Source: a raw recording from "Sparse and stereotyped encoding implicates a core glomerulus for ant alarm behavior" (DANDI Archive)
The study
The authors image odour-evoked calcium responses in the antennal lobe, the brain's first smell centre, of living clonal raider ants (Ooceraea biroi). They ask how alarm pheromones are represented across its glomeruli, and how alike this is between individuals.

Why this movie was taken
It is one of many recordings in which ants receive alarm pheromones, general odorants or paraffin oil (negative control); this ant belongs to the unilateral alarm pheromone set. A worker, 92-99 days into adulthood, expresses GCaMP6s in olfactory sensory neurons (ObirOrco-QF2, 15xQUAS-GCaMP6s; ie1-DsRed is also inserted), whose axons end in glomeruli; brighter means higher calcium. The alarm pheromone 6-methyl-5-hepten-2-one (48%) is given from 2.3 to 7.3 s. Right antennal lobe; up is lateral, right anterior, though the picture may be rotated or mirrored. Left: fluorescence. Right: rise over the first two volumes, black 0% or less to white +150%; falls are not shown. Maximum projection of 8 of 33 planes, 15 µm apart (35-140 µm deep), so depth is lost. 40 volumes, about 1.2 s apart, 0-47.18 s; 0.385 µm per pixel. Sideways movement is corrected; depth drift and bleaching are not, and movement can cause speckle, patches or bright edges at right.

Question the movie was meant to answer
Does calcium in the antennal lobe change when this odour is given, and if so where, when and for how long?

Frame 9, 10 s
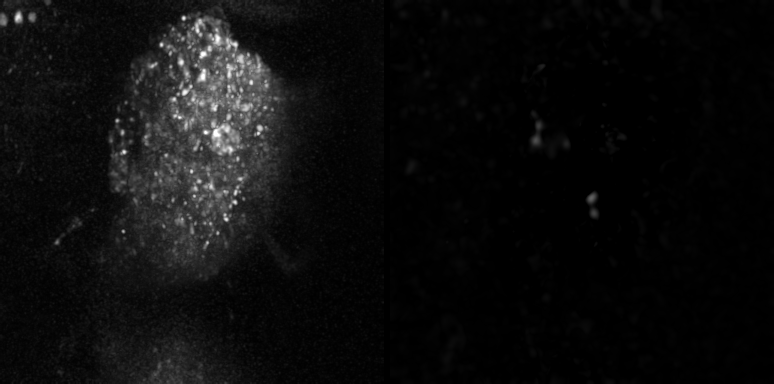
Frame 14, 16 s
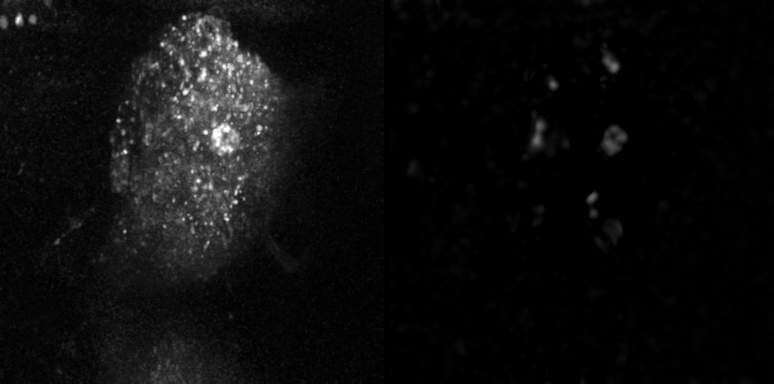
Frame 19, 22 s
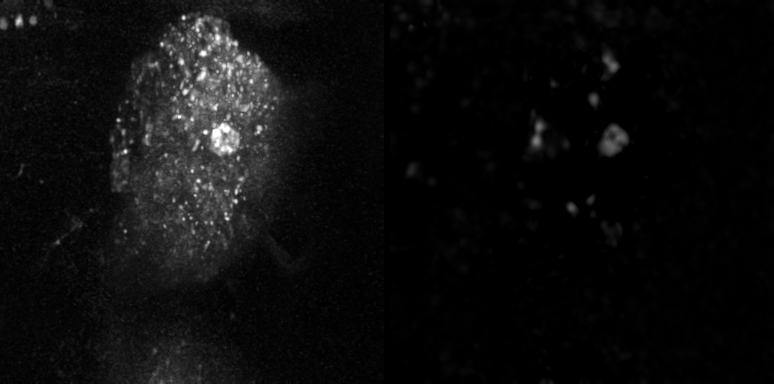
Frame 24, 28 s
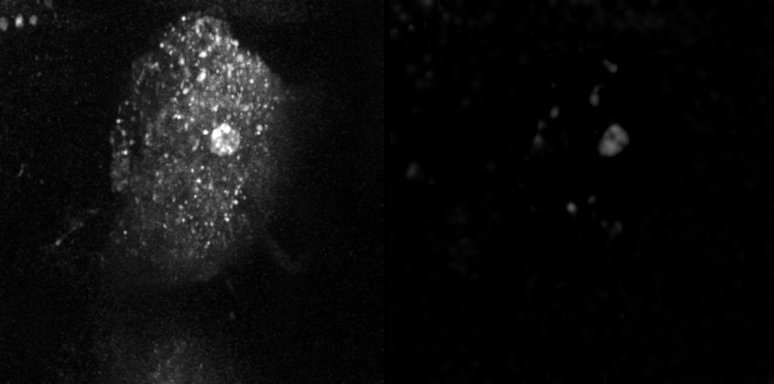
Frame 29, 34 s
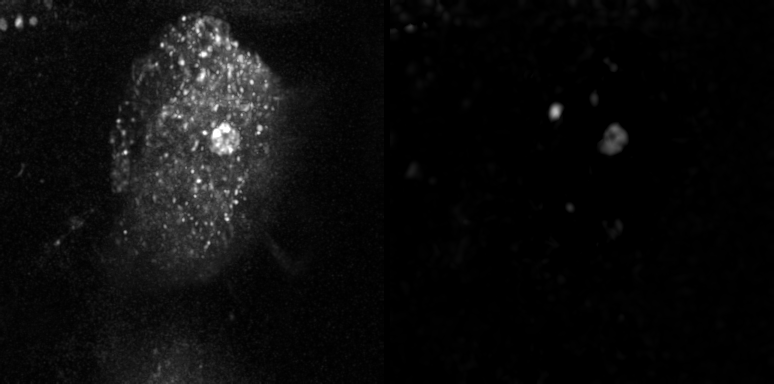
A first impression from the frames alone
Sensory terminals of one glomerulus keep gaining calcium for about 18 s after a 5 s alarm pheromone pulse, then plateau without recovery. Seen in frames: the compartment brightens from 6-7 s, climbs to about 25 s although the valve closes at 7.3 s, and is still the brightest unit at 47 s. Its slight later dimming matches the loss across the lobe. Known: GCaMP6s decays within seconds, so it could not produce a continuing climb and a plateau this long. Inference: calcium entry continues, through odour lingering in the chamber or antennal cuticle, prolonged receptor firing, or slow terminal clearance. A prolonged alarm signal could keep a worker aroused after the pheromone has gone. The notes report the same glomerulus and time course in a second trial, which makes chance drift unlikely but does not separate these causes.

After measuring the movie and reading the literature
Odour response far outlasts a five-second pulse
In ants given a five-second puff of an alarm-type odour, one spot in the brain's first smell centre keeps brightening for 10-20 seconds after the puff and is still bright at 47 seconds, but the movies cannot tell lingering odour from a lasting response of the smell neurons.

What cannot be tested comes first: no odour measurement, calcium-independent marker or paraffin oil movie was available, so the cause stays open.

A clonal raider ant received 48% 6-methyl-5-hepten-2-one for five seconds while calcium was imaged in olfactory sensory axon terminals. One round glomerulus, about 10 µm across, brightens and stays bright. Normalised to the lobe it reaches 10% of maximum at 7.3 s, 50% at 11.9 s, 90% at 21.5 s, and keeps 95% at 47 s; without normalising, 77%. None of 581 other discs matches it. Surrounding texture is stable during the rise (0.84-0.91), so drift in depth is not the cause here.

The rise outlasts the pulse in 4 of 4 recordings of this odour, from three ants. Three of the four, from two ants, are free of a depth jump during the rise. In the fourth, the 141 s recording, depth shifts as the signal rises, and one later shift hides the glomerulus almost completely. These movies keep only 8 of 33 planes, 15 µm apart, in maximum projection, so a glomerulus can enter or leave a sampled plane; that could have produced part of that fourth rise.

'Without recovery' is too strong. The long recording falls nearly to baseline, with a time constant of 50-111 s depending on normalisation, partly at matched depth. 'Eighteen seconds after the pulse' is also generous: responses begin at 5.7-7.9 s and the published analysis for this rig treats frames 1-5 as baseline, so odour may arrive about 3 s late.

Indicator kinetics alone cannot explain a continued climb. I favour odour persisting at the antenna or in the line at this high dose. The two 12% recordings lack the plateau, but odour, dose and glomerulus differ. One shows a weak, unmatched response, and the other shows this glomerulus fading in step with depth change (r 0.96), so neither is a firm control and the latter does not show carry-over.

The reader omitted one known rival. In Drosophila, 5 s of odour evokes calcium in receptor neuron terminals for about 40-90 s, with a delayed component from intracellular stores (PMC3226658). That matches compartment, pulse and duration. What remains new is the ant, the single glomerulus and this ketone.

The source paper could not be read. Its group's follow-up integrates responses to frame 40, so slow kinetics were probably visible to the authors. Prolonged arousal is untested.

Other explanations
1) Prolonged OSN signalling not needing odour (sustained firing, or calcium-store release in terminals): about 30%. For: Drosophila ORN terminals given 5 s of odour respond for about 40-90 s with a delayed store-dependent component (PMC3226658). Against: that study also used undiluted odour; nothing here separates the two.
2) Depth drift, projection or bleaching: under 5% for the main movie, where texture is stable through the rise; substantial for the rise in rec_15993321 and for the fade in rec_15999657. Several small flashing spots in the main movie (y 66, x 222, a single-frame step; y 112, x 164) may be drift.
3) Slow GCaMP6s unbinding or saturation alone: under 5% (established kinetics of seconds), but may slow the tail.
4) Delivery delay: explains timing, not the plateau. Responses begin at 5.7-7.9 s, and the published analysis takes frames 1-5 as baseline and 9-14 as peak; odour may arrive about 3 s late, leaving a true post-pulse climb of roughly 10-15 s.

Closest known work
Nearest: PMC3226658 (opened, passages): Drosophila ORN axon terminals, 5 s odour, calcium response about 67 s (spearmint), 40 s (citronella), 90 s (octanol), with a delayed store-dependent component. Same compartment and pulse length, similar duration. Differs: fly, aequorin bioluminescence, undiluted non-alarm odours. Left as new: an ant, one identified position in the lobe, this ketone.
PMC5960692 (opened, passages): Drosophila ORN axons, 10 s odour with PID-checked pulses; median 27% of responses 'prolonged', but in most glomeruli positive responses reach baseline within the 20 s recording.
PMC11265976 (opened, passages): same ant, rig and indicator; 3-hexanone responses in PG_b decline more slowly in old ants.
PMC2841603 (opened, passages): Camponotus fellah projection neurons, 1 s odour; return over several seconds, some prolonged tonic components; second-order cells.

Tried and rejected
Depth drift as the whole cause in the main movie: rejected. Carry-over in rec_15999657: rejected as evidence. Small spots in the main movie as fast-recovering controls: rejected, because several are single-frame steps or specks. The rec_15995994 unit as a firm fast-recovery control: downgraded, because it is weak (49 of 583 null discs are as high at 18-47 s), unmatched, and has a second hump when its surroundings also rise. The exact 99 s time constant: downgraded to a 50-111 s range. Searches for sustained insect receptor responses: a check gave PMC3226658.

